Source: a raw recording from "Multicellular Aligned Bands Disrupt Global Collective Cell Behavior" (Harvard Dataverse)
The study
The authors confine cells to microcontact-printed circular collagen islands on soft gels (about 20 kPa polyacrylamide) and study their collective behaviour. Other experiments, not shown here, include time-lapses and calcium depletion.

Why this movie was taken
It is one of many untreated islands imaged about daily to follow each island through culture. Cells are primary pig aortic valve interstitial cells (inferred from the paper; files are unlabelled) in DMEM with 10% serum. Single panel, grey 10x phase contrast, no fluorescent marker shown; a caspase dye was reportedly added before imaging. The island is nominally 400 µm across; about 1 µm per pixel (inferred). Four frames: culture day 1 (0.0 h, about 24 h after seeding), day 2 (27.4 h), day 3 (50.8 h) and day 4 (80.1 h). Medium was reportedly changed every 48 h. The island was relocated and cropped at each visit, so position, focus and contrast vary, and single cells cannot be followed between frames. Background was evened out and one fixed contrast applied.

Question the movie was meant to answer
How are the cells on a confined circular island shaped and arranged, and what, if anything, changes over days 1 to 4?

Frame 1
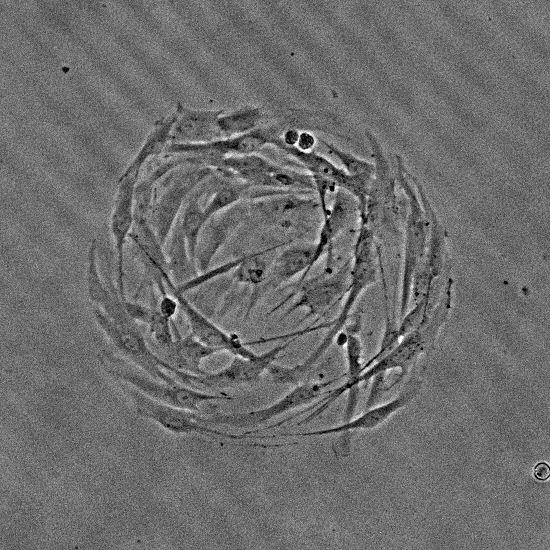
The cells on this island are probably aortic valve interstitial cells, the fibroblast-like cells that maintain the leaflet's matrix. In other work, serum and stiff substrates push such cells toward a contractile myofibroblast state, in which actomyosin stress fibres pull on integrin adhesions. Here they can grip only the printed collagen, because bare polyacrylamide resists protein adsorption and adhesion. Neighbours can also pull on one another, so the island becomes a small mechanically coupled tissue, and the daily visits ask whether its arrangement holds, fills in or fails.

About a day after seeding, the cells have attached, spread and taken on the island's circular outline. Those at the rim are spindle-shaped and lie along the edge in overlapping arcs, as expected when cells cannot extend outward and elongate along the boundary. Inside, order is weaker: very thin, broadly spread cells, some with straight ridges that may be stress fibres or retraction folds, lie beneath or beside narrow processes that cross at steep angles. The layer is uneven, with small openings that may be cell-free. A few compact, rounded cells sit on it; they could be dying, loosely attached or in mitosis, and phase contrast alone cannot decide. One frame cannot show whether the ring is rotating or under tension.

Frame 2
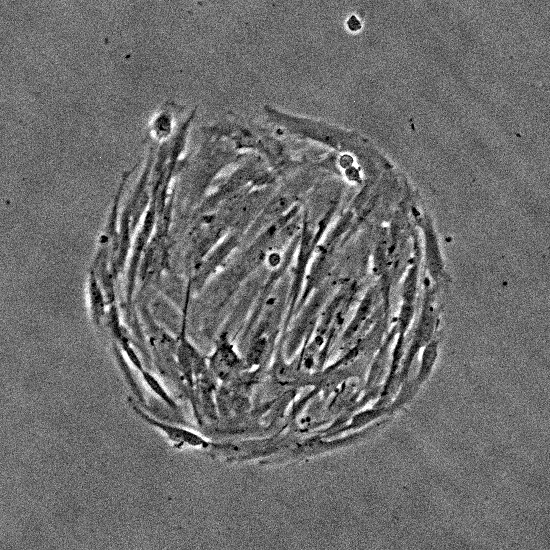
Over the past day the interior cells have gone from loosely arranged to locally ordered. Through the middle, narrow cells and ridges now run roughly parallel along one diagonal, where broad, thin cells and steeply crossing processes lay before. In other cultures, crowded spindle cells align by steric contact and contact guidance, and shared actomyosin tension can reinforce a common axis; either could act here. The rim cells still follow the edge, so two orders coexist: they blend along the flanks but conflict toward the ends of the diagonal, and the lower interior remains mixed.

The earlier openings are no longer evident, and the layer looks denser with stronger cell borders. Division, inward movement or thickening under contraction could explain this, though focus also affects border contrast. The island keeps its footprint, so adhesion is holding against whatever tension exists. Rounded cells, including a touching pair near the rim, remain ambiguous between division and death.

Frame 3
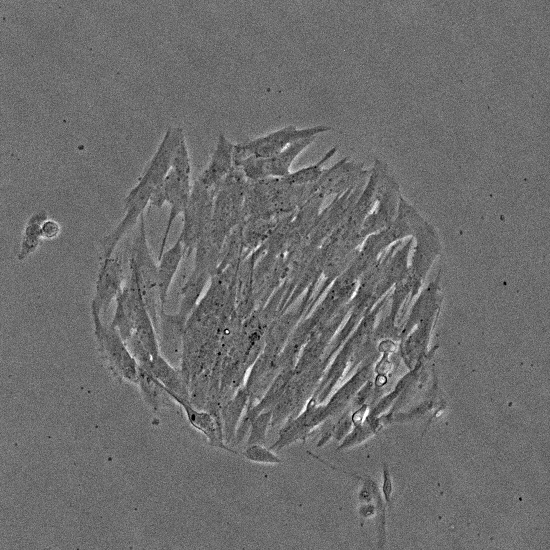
The interior's shared axis has spread outward and displaced the rim's circular order at the two ends of the axis. Elongated cells now run along the same diagonal across most of the island. One straight axis cannot follow a circle all the way round. Where it meets the boundary steeply, across the upper right and over a shorter stretch at the lower left, cells no longer follow the edge and some end in pointed tips, leaving it notched. Along the lower right, axis and edge are nearly parallel and the cells there fit both; on the left flank cells still follow the rim even where it departs from the axis. In other work, rat embryonic fibroblasts on circular patterns turned from circumferential to radial at the rim by 48 h, which required contractility and cell-cell adhesion (PMC8478414). Steric alignment and shared contractility could both act here; static daily views cannot separate them.

The layer has also opened up: smooth-edged gaps separate cells on the left, a pocket opens through the upper edge, and narrow slits, some perhaps only bright borders, lie along the axis. Tension, cell loss or rearrangement could open them. Concave edges between pointed attachments fit pulling but do not measure it. Bubble-like rounded cells near the lower-right rim may be dying. A few cells lie outside the circle, so confinement is imperfect, perhaps through stray collagen or deposited matrix.

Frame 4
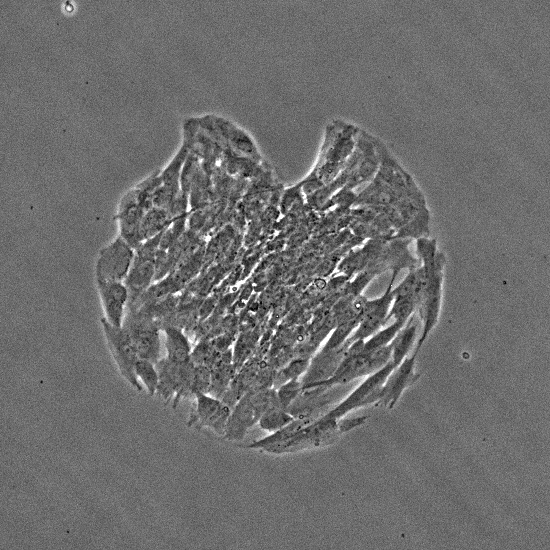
The island has partly failed at its edge while its interior has become more compact and less elongated in pattern. Cells have withdrawn from the upper boundary, leaving a smooth, concave bay that reaches about a third of the way to the centre (roughly 60 µm) between two lobes that still hold the original outline. The bay is local: it removes only about 3% of the island. An edge under tension between firm anchors would take this shape, so contractility may have overcome adhesion there, perhaps starting from the gaps seen at that edge a day earlier. Local death, or dislodgement at a medium change, could also have begun it, and one daily view cannot time it. The upper-left edge is also scalloped, and the lower-left edge is frayed into short parallel spikes that may be retraction fibres, so the bay is only the largest retreat.

The large left-hand gaps have closed, and cells there are now shorter and more polygonal, though smaller openings remain at the lower left and right. The centre has turned granular, with stronger bright borders, suggesting crowded, thicker cells or partial separation between them; focus may contribute. The diagonal axis persists but its order has fallen by about 40%, as expected if central cells have become more compact. A thin line, possibly a fold or contractile bundle, runs from the bay's base into the left lobe. Long cells along the lower right still follow the edge, where it runs nearly parallel to the axis. The nearby cells outside the circle are gone.

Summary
These cells, probably valve interstitial cells, can adhere well only where collagen is printed, so each cell's shape depends on the boundary, its neighbours and its own contractility. At 0 h spindle cells lay along the rim in arcs around a loosely ordered interior of thin, spread cells. By 27 h the layer looked denser and interior cells shared a diagonal axis, with about twice the earlier orientation order, while rim cells still mostly followed the edge. By 51 h (the camera time of the visit labelled 53 h) that axis crossed most of the island; edge-following was lost where the axis met the rim steeply, at the upper right and lower left, but persisted on the left flank and lower right. Gaps had opened and the edge was notched. By 80 h cells had withdrawn from a bay in the upper edge, about a third of the radius deep, and the lower-left edge was frayed; the centre was compact and granular, left-hand cells were shorter and more polygonal, and the axis persisted with about 40% less order. Steric alignment and shared contractility could have driven the ordering, and tension exceeding local adhesion could explain the bay. Forces, division and death were not measured.

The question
Partly answered. Cells began elongated around the rim with a less ordered interior (0 h), gained a diagonal interior axis (27 h), extended it to the rim at the axis ends (51 h), then lost part of the upper edge while the interior became compact and less aligned (80 h). The circular outline held approximately until 51 h, already notched, and clearly failed in one place by 80 h, though the bay removed only about 3% of the island. Three other untreated islands of the dataset also gained one interior axis after day 1 and later showed a notch, slit or bay in the rim, so the sequence is not peculiar to this island, but four islands do not give a frequency. Causes, exact timing, cell numbers and individual movements remain unknown.

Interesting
First, the diagonal axis keeps a similar direction from 27 to 80 h, turning by only about 10°. Each of the other three islands also roughly keeps its own axis between visits, but the axes differ between islands, which argues against one cue shared by all of them, if all were mounted alike. Early alignment may become self-reinforcing. Persistence is fairly clear; its cause is uncertain. Rotate dishes, and inhibit myosin.

Second, the upper edge may be a lasting weak point: it lacks a continuous band of rim cells at 27 h, is notched at 51 h and holds the bay at 80 h. The bay lies about 20 to 30° from the upper end of the axis, and in the three other islands the breach also lies near an end of the axis, so steep arrival of aligned cells may weaken the rim; sparse collagen remains possible. Confidence is moderate for the association, low for the cause. Label the printed collagen, then combine time-lapse with traction microscopy.

Third, left-hand cells change from elongated around gaps at 51 h to polygonal and closely packed at 80 h. Rat embryonic fibroblasts on circular patterns also become more compact, between 24 and 48 h, and retract on soft substrates, and their accompanying rim realignment needs contractility and cell-cell adhesion (PMC8478414). Crowding, stronger adhesion or released tension could explain the change here. The shape change is fairly certain, its cause is not. Count nuclei and stain for cadherins, F-actin and alpha-smooth muscle actin.

